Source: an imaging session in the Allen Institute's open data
# Seen in time, answered too late: upper-layer visual cortex in a sprinting mouse

On its first day with a new set of pictures, this mouse earned water for only 26% of the picture changes it was meant to report. The score suggests that it could not tell the pictures apart. Yet the excitatory cells of its primary visual cortex identified each incoming picture within 0.15 s, and the mouse answered 88% of the changes. It was nearly always running, and stopping to lick usually took it just past the deadline.

That accident separates seeing a change from being rewarded for it. The cells responded to a change about equally well whether water followed or not, but as the mouse began to drink their visual responses fell by half for about two seconds. A second strong influence was the position of the eye, which helped decide which cells a picture recruited. Once the mouse was moving, its speed mattered little to the cells.

## The circuit and the experiment

Layer 2/3 of primary visual cortex (V1) receives visual input largely through layer 4 and passes its output to deeper layers and higher visual areas. Its excitatory cells each respond to particular features in a small part of the visual field. Local inhibitory cells and brain-wide arousal signals set how strongly they respond.

This Allen Institute session followed 511 excitatory cells, 175 µm deep in a patch about 0.4 mm across, in a 134-day-old male. The cells made GCaMP6s, a protein that brightens when spikes let calcium in. A "response" below is the fresh brightening that a picture causes. An "event" is a detected calcium jump, probably most often a burst, since imaging of this kind misses most single spikes (Huang et al., 2021, eLife). The glow takes seconds to fade, so one large burst can register as several events.

The mouse was head-fixed on a running disc. For an hour, a natural picture flashed for 0.25 s every 0.75 s, repeating until another of eight replaced it. A lick within about 0.75 s of the change earned water, while a premature lick postponed the change. Occasionally a flash was omitted. Grey screens came before and after the task, and a short film, repeated ten times, came last. The mouse knew the task but had never seen these pictures. All measurements come from this one session; other work is cited or named as such.

## The cortex is fast and the body is slow

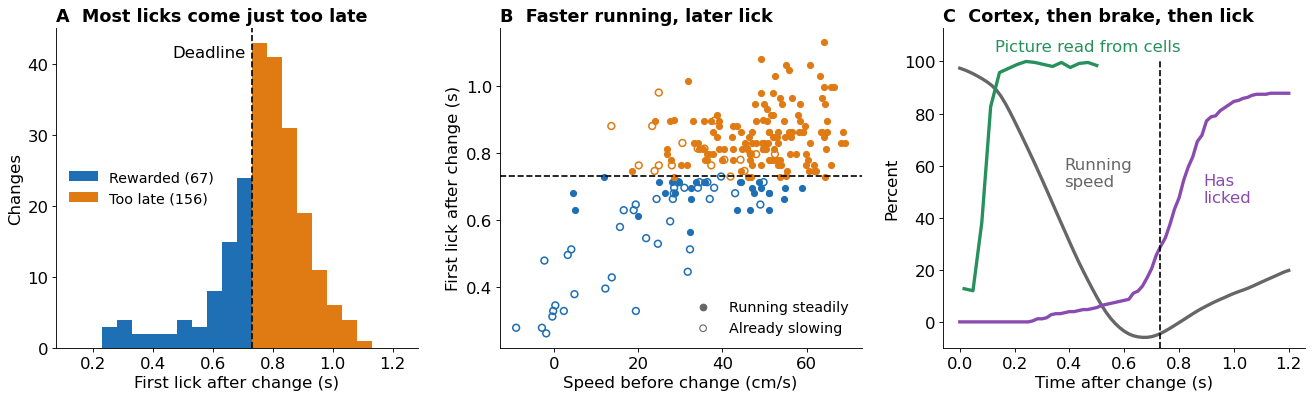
The mouse ran 1.2 km during the task, typically at 47 cm/s when a change arrived. It licked within 1.25 s of 223 of the 254 scored changes, compared with 4 of 37 sham changes in which the picture stayed the same. Only 67 of those licks were in time. The other 156 missed the deadline by a median of 0.10 s (panel A).

Most of the delay came after V1 had identified the picture (panel C). On held-out trials, the cells' activity gave the right answer about 80% of the time by 0.11 s and 95% of the time by 0.15 s, against a chance level of 12.5%. Braking began at about 0.15 to 0.2 s. The mouse came to rest at a median of 0.47 s, and its tongue reached the spout about 0.35 s later.

Below 35 cm/s the mouse won water on 63% of changes, and above 50 cm/s on 6% (panel B). Much of that advantage was a head start. On 38 of the 67 rewarded trials it was already slowing when the change appeared. Similar slowing before an unchanged picture ended in an equally prompt lick half the time, so many rewards were probably lucky guesses. From a steady run it won only 15% of the time, typically licking at 0.74 s when slow and 0.85 s when fast. The main obstacle appears to be that this animal stopped before it licked.

**The cells signalled the change whatever the outcome.** The population response to a change was 1.60 times the response to a well-repeated picture on rewarded trials, 1.62 times on late trials and 1.46 times on the 31 trials with no lick. That small shortfall was not reliable in the first 0.2 s, when the activity pattern distinguished a change from a repeat with scores of 0.94, 0.95 and 0.96 for the three outcomes (0.5 is chance and 1 is perfect). When the mouse stopped and licked for an unchanged picture, the same early signal was absent (0.52).

The later part of the response was slightly less distinctive on trials with no lick, but by then the animal's movements differed too. Those trials clustered in fast running, in the middle of the hour and on three of the pictures. This patch of V1 thus reported the screen, and its early activity did not predict the choice. The errors probably arose downstream, or in cortex outside the imaged patch.

## Visual responses halve just after a reward

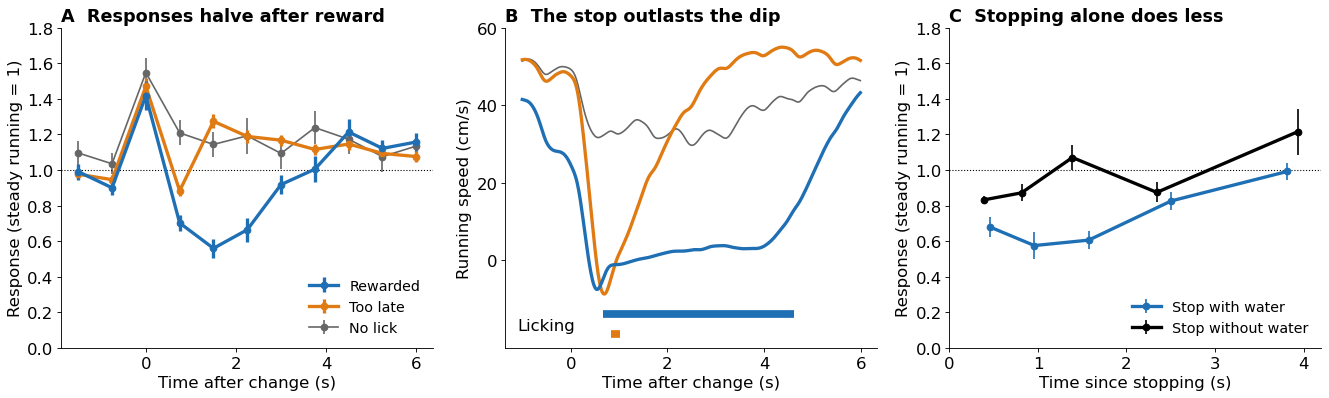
After a late lick the mouse typically licked twice, found nothing and was running again by 1.5 s. After a timely lick it stayed for about 30 licks and set off at about 5 s. The pictures kept flashing in both cases.

The 148 most strongly driven cells treated those flashes very differently. At 1.5 and 2.25 s after the change, their responses on rewarded trials were 52% of those on late trials (95% confidence interval 43 to 62%; panel A). The fall appeared in 127 of the 148. Among all 511 cells, at least 89 fell reliably and almost none rose, so no sizeable group took over to signal the reward. The picture could still be identified from the population on 86% of these flashes, down from 100%.

The deadline provides something close to an experiment. Licks that fell within about 0.08 s on either side of it followed equally large responses to the change, though the timely ones came from somewhat slower running. Yet the subsequent responses on the 37 rewarded trials were 46% of those on the 54 unrewarded ones.

The obvious explanation is that the mouse had stopped running, since locomotion is known to raise the gain of these cells (for example Heintz et al., 2022, Nature Communications). Stopping does contribute, but an unrewarded stop lowered responses by only about a fifth (panel C). Moreover, **the cells recovered while the mouse was still standing and licking** (panels A and B). Their responses were 0.59 of the steady-running level at 0.5 to 1.7 s after the water arrived, and 1.00 at 2.7 to 4.5 s. The pupil was equally constricted at both times. Discrete events also recovered, from 0.43 to 0.78. Once the mouse was moving, extra speed added nothing, and responses varied by less than 10% from 20 to over 60 cm/s.

The eye stayed open during the dip. The brain shifted slightly sideways, but similar shifts without water left responses nearly intact. The resting brightness of quiet cells fell by only 3%, which argues against a large loss of focus. A plausible guess is that the start of drinking briefly withdraws the arousal input that normally relieves these cells of inhibition. Their recovery might then reflect preparation to run again. This session cannot separate the reward itself from the swallowing and the intense licking that come with it.

## A small eye movement changes which cells respond

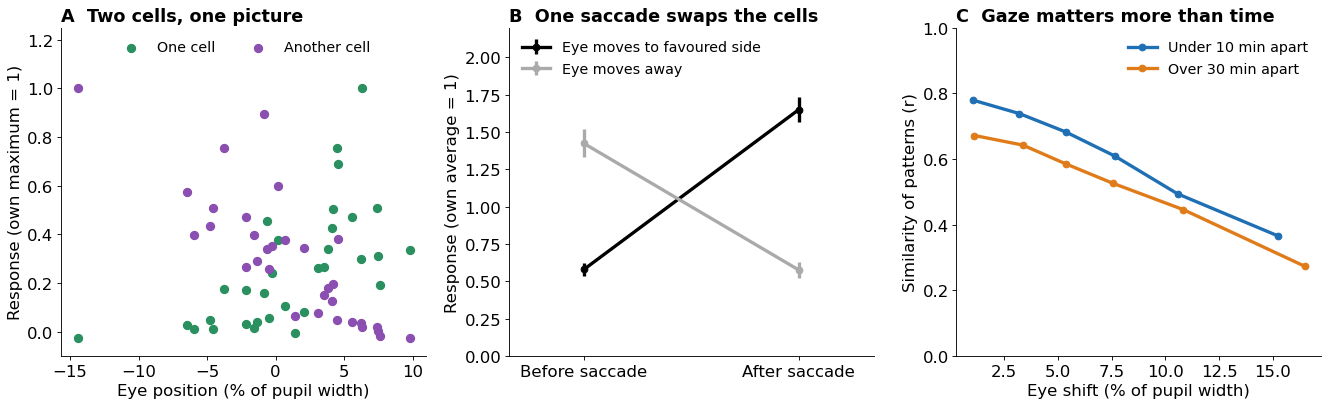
The same picture could drive a cell hard on one appearance and barely at all on another. Part of this apparent unreliability came from the eye. The mouse made about four quick horizontal eye movements, or saccades, per minute and held its gaze between them. Nearly all its eye positions fell within a span of about a fifth of the pupil's width.

That was enough to matter for 63 of the 148 strongly driven cells (43%), after allowing for running, pupil size and elapsed time. Mismatching the eye record and the responses yielded about 3 such cells. In the affected cells, the response typically differed three- to fourfold between the two outer thirds of the eye's range. Thirty-one favoured one side and 32 the other, even among cells that preferred the same picture (panel A shows a clear pair). The summed response therefore changed little while the responding cells changed.

**One saccade was enough to make the swap** (panel B). When the eye moved while a picture was repeating, cells that favoured the new position went from 0.58 to 1.65 times their average response within two flashes. Cells that favoured the old position went from 1.42 to 0.58. Each cell's preference, taken from other appearances of the picture, predicted the direction of the swap for 122 of 129 saccades.

The likely mechanism is that the picture slides across the retina, carrying an edge or texture into or out of a cell's receptive field. If cells instead carried a signal for eye position itself, each should favour the same side for every picture. Of 23 affected cells that also responded to a second picture, only 11 did so, as expected by chance.

A typical gaze shift altered the population pattern about as much as half an hour of experience did, and a large one altered it more (panel C). Two appearances of a picture less than ten minutes apart, with the eye in the same place, gave patterns that correlated at 0.78. Separating them by more than 30 minutes lowered this to 0.67. Keeping them close in time but shifting the eye by more than about 9% of the pupil's width lowered it to 0.46. Slow drift also existed, with 30 cells weakening and 19 strengthening over the hour, though a gradual change of focus could contribute to that.

The picture's identity survived these swaps. Patterns learned at one end of the eye's range identified 89 to 96% of flashes at the other. Downstream areas could recognise these eight pictures across small gaze shifts, provided they listened to many cells.

## A minority of cells does most of the work

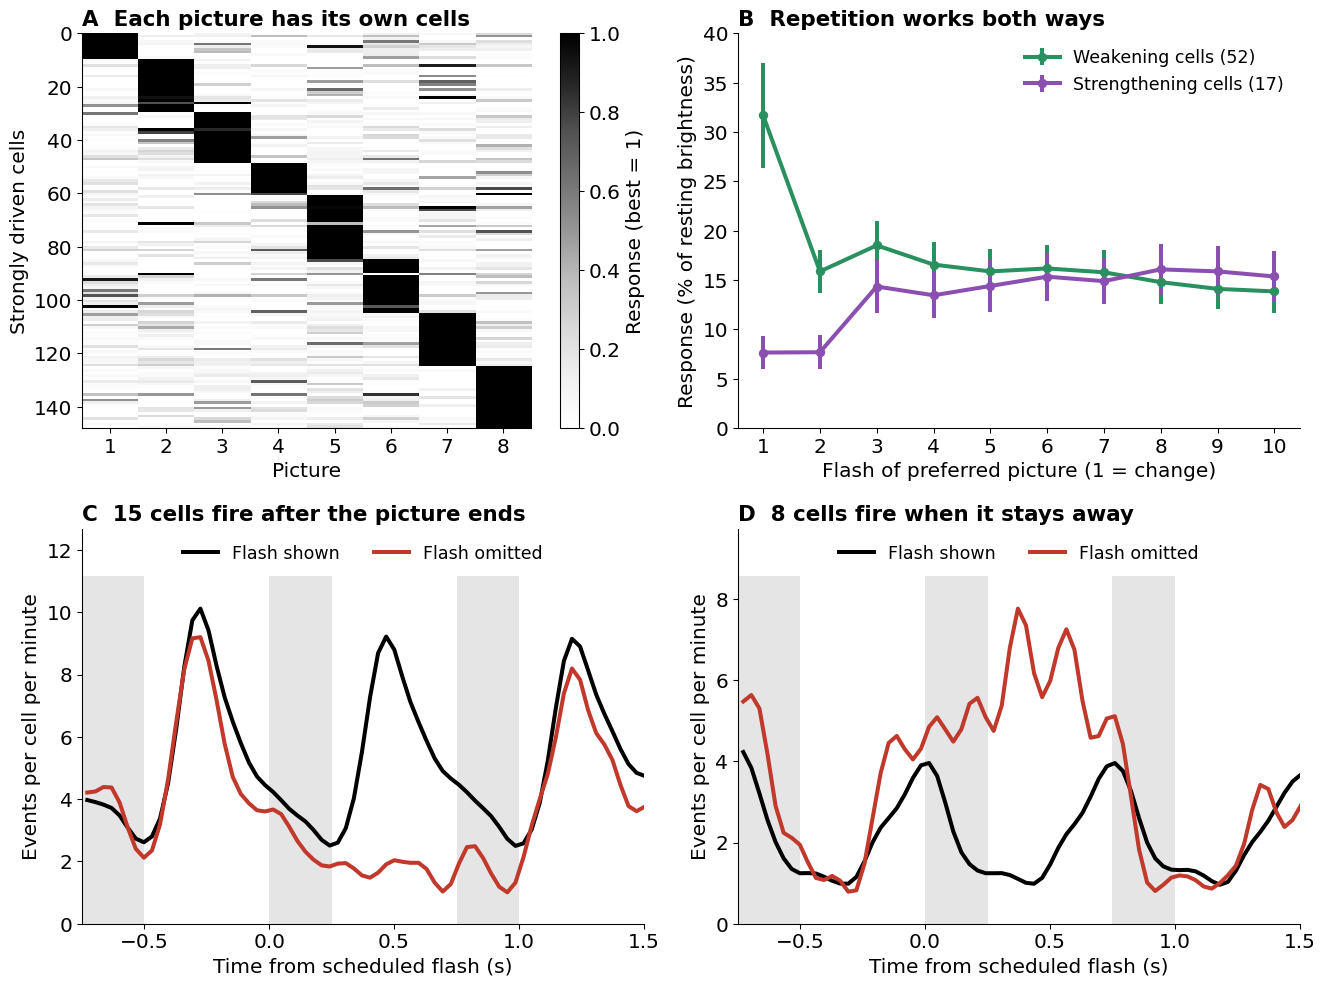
Most cells (91%) brightened detectably to at least one picture, but usually so faintly that light from neighbouring fibres may account for some of it. The 148 strongly driven cells, 29% of the population, were those whose best response averaged more than 5% of resting brightness. They were highly selective. For 116 of them, no second picture reached half the best response. Each picture was the favourite of 10 to 24 such cells (panel A), and the whole population identified the picture on 99.5% of held-out flashes.

Discrete events were rare and unequally shared. The median cell produced 0.55 per minute, and **about 30 cells supplied half of all event activity**, counted by size and leaving out mere afterglow. A typical flash produced events in 7 of the 511 cells. Even a strongly driven cell typically produced one on only 16% of flashes of its favourite picture. The median event was a 30% brightening, with nine in ten lying between 12% and 67% in a roughly log-normal distribution. Such sparseness is what one would expect if strong inhibition lets only the best-matched cells burst.

The activity depended on the pictures. Cells averaged 1.9 events per minute while the mouse ran late in the task, but 0.37 while it ran at a broadly similar speed in front of the grey screen that followed.

Seventy-two cells (14%) produced events with no detectable relation to the pictures or the film. Only 6 of them also lacked any graded response. Some quiet cells were probably just poorly matched to the eight pictures: the 126 that were quietest in the first half hour averaged 0.17 events per minute in the second, then 1.0 during the film. Cells that never fired would probably not have been found at all, so the true silent fraction is unknown.

## Repetition weakens some cells and strengthens others

A change produced events in a median of 14 cells, twice as many as a well-repeated picture. Beneath that familiar result lay two opposite behaviours (panel B above). Fifty-two strongly driven cells responded about twice as much to the first flash of their picture as to later ones, and most of their decline was complete by the second flash. Seventeen did the reverse, roughly doubling their response by the third flash and holding it, although the gain was nearer 1.5-fold on trials not used to pick them. The other 79 showed no reliable trend. A cell's tendency was consistent between separate halves of the trials (correlation 0.68).

Weakening won overall. Across the strongly driven cells, the first flash of a favourite picture evoked about 1.4 times the response to later ones, with the exact figure depending on how much glow carries over between flashes. A change also recruited extra cells, so that about 225 passed the mark for strong drive on a first flash, against about 155 after several repeats.

Heintz and colleagues found similarly opposed forms of adaptation to contrast in mouse V1 and traced them to the balance of input from parvalbumin and somatostatin inhibitory cells. The same circuit could be at work here, with one group of excitatory cells marking a picture's arrival and another its persistence.

Adaptation could also be the memory that the task requires. A model with depressing synapses predicts that a pause will let responses recover and make an old picture seem new (Hu et al., 2021, PLoS Computational Biology). Like the mice in that study, this one behaved that way. It licked after 38% of the flashes that followed an omission, against 10% of ordinary repeats and 8% of the omissions themselves. The cells partly recovered too. Their response rose by 10 to 20% after an omission and their early pattern became more change-like, although that pattern did not predict which flashes drew a lick.

## Two kinds of cell fire in the gaps

Omitting a flash cut the number of cells producing events by about 70%, so the population as a whole raised no alarm at a missing picture. It did, however, reveal two small groups that are active between pictures (panels C and D above, where shading marks scheduled flashes).

Fifteen cells (3%) fired most about 0.2 s after a picture disappeared. When the flash was omitted, their rate at that moment fell from 8.1 to 1.7 events per minute. They need a picture to end, as expected of a response to its offset or a rebound from inhibition.

Up to eight other cells (1.6%) were suppressed by pictures. They fell to 1.2 events per minute after each flash, climbed during the gap, and reached 6.0 when the flash failed to come. They might seem to be signalling a broken expectation, but they were already rising before the flash was due, and they fired at nearly 4 per minute on a prolonged grey screen. Release from picture-driven inhibition probably explains most of their activity. The group is tentative, as only three stood out in each half of the trials taken alone, and one cell supplied over half of the events during omissions and grey.

## Responses to new pictures fade little within the hour

Across sessions, unfamiliar pictures are known to evoke more activity in these cells than familiar ones (Garrett et al., 2020, eLife). One might expect that excess to drain away during the first hour of exposure. Here the decline was small and came mostly at the start.

First encounters could be dramatic. One picture's first flash produced events in 141 cells, compared with a median of 19 on its later arrivals. Across the seven pictures first met at a change, the population response was typically 27% larger than on the same picture's later arrivals. But other changes in those early, highly aroused minutes were raised too, and they recruited nearly as many cells (19 against 22), so novelty and arousal cannot be separated.

From each picture's third appearance onward, the population's response to a change showed no trend (correlation with time −0.02), although every picture was flashed more than 470 times. Responses to repeats slipped by about 8%. Of the 148 strongly driven cells, 127 had the same favourite in the first and last thirds of the task.

This session contains no familiar pictures, so it cannot measure how much novelty raised the responses. It does suggest that the lasting quietening that comes with familiarity needs more than one hour of the task, and perhaps an interval of rest. Within that hour, the cells' responses depended far more on which picture had just been shown, where the eye was pointing and whether the mouse had just begun to drink.

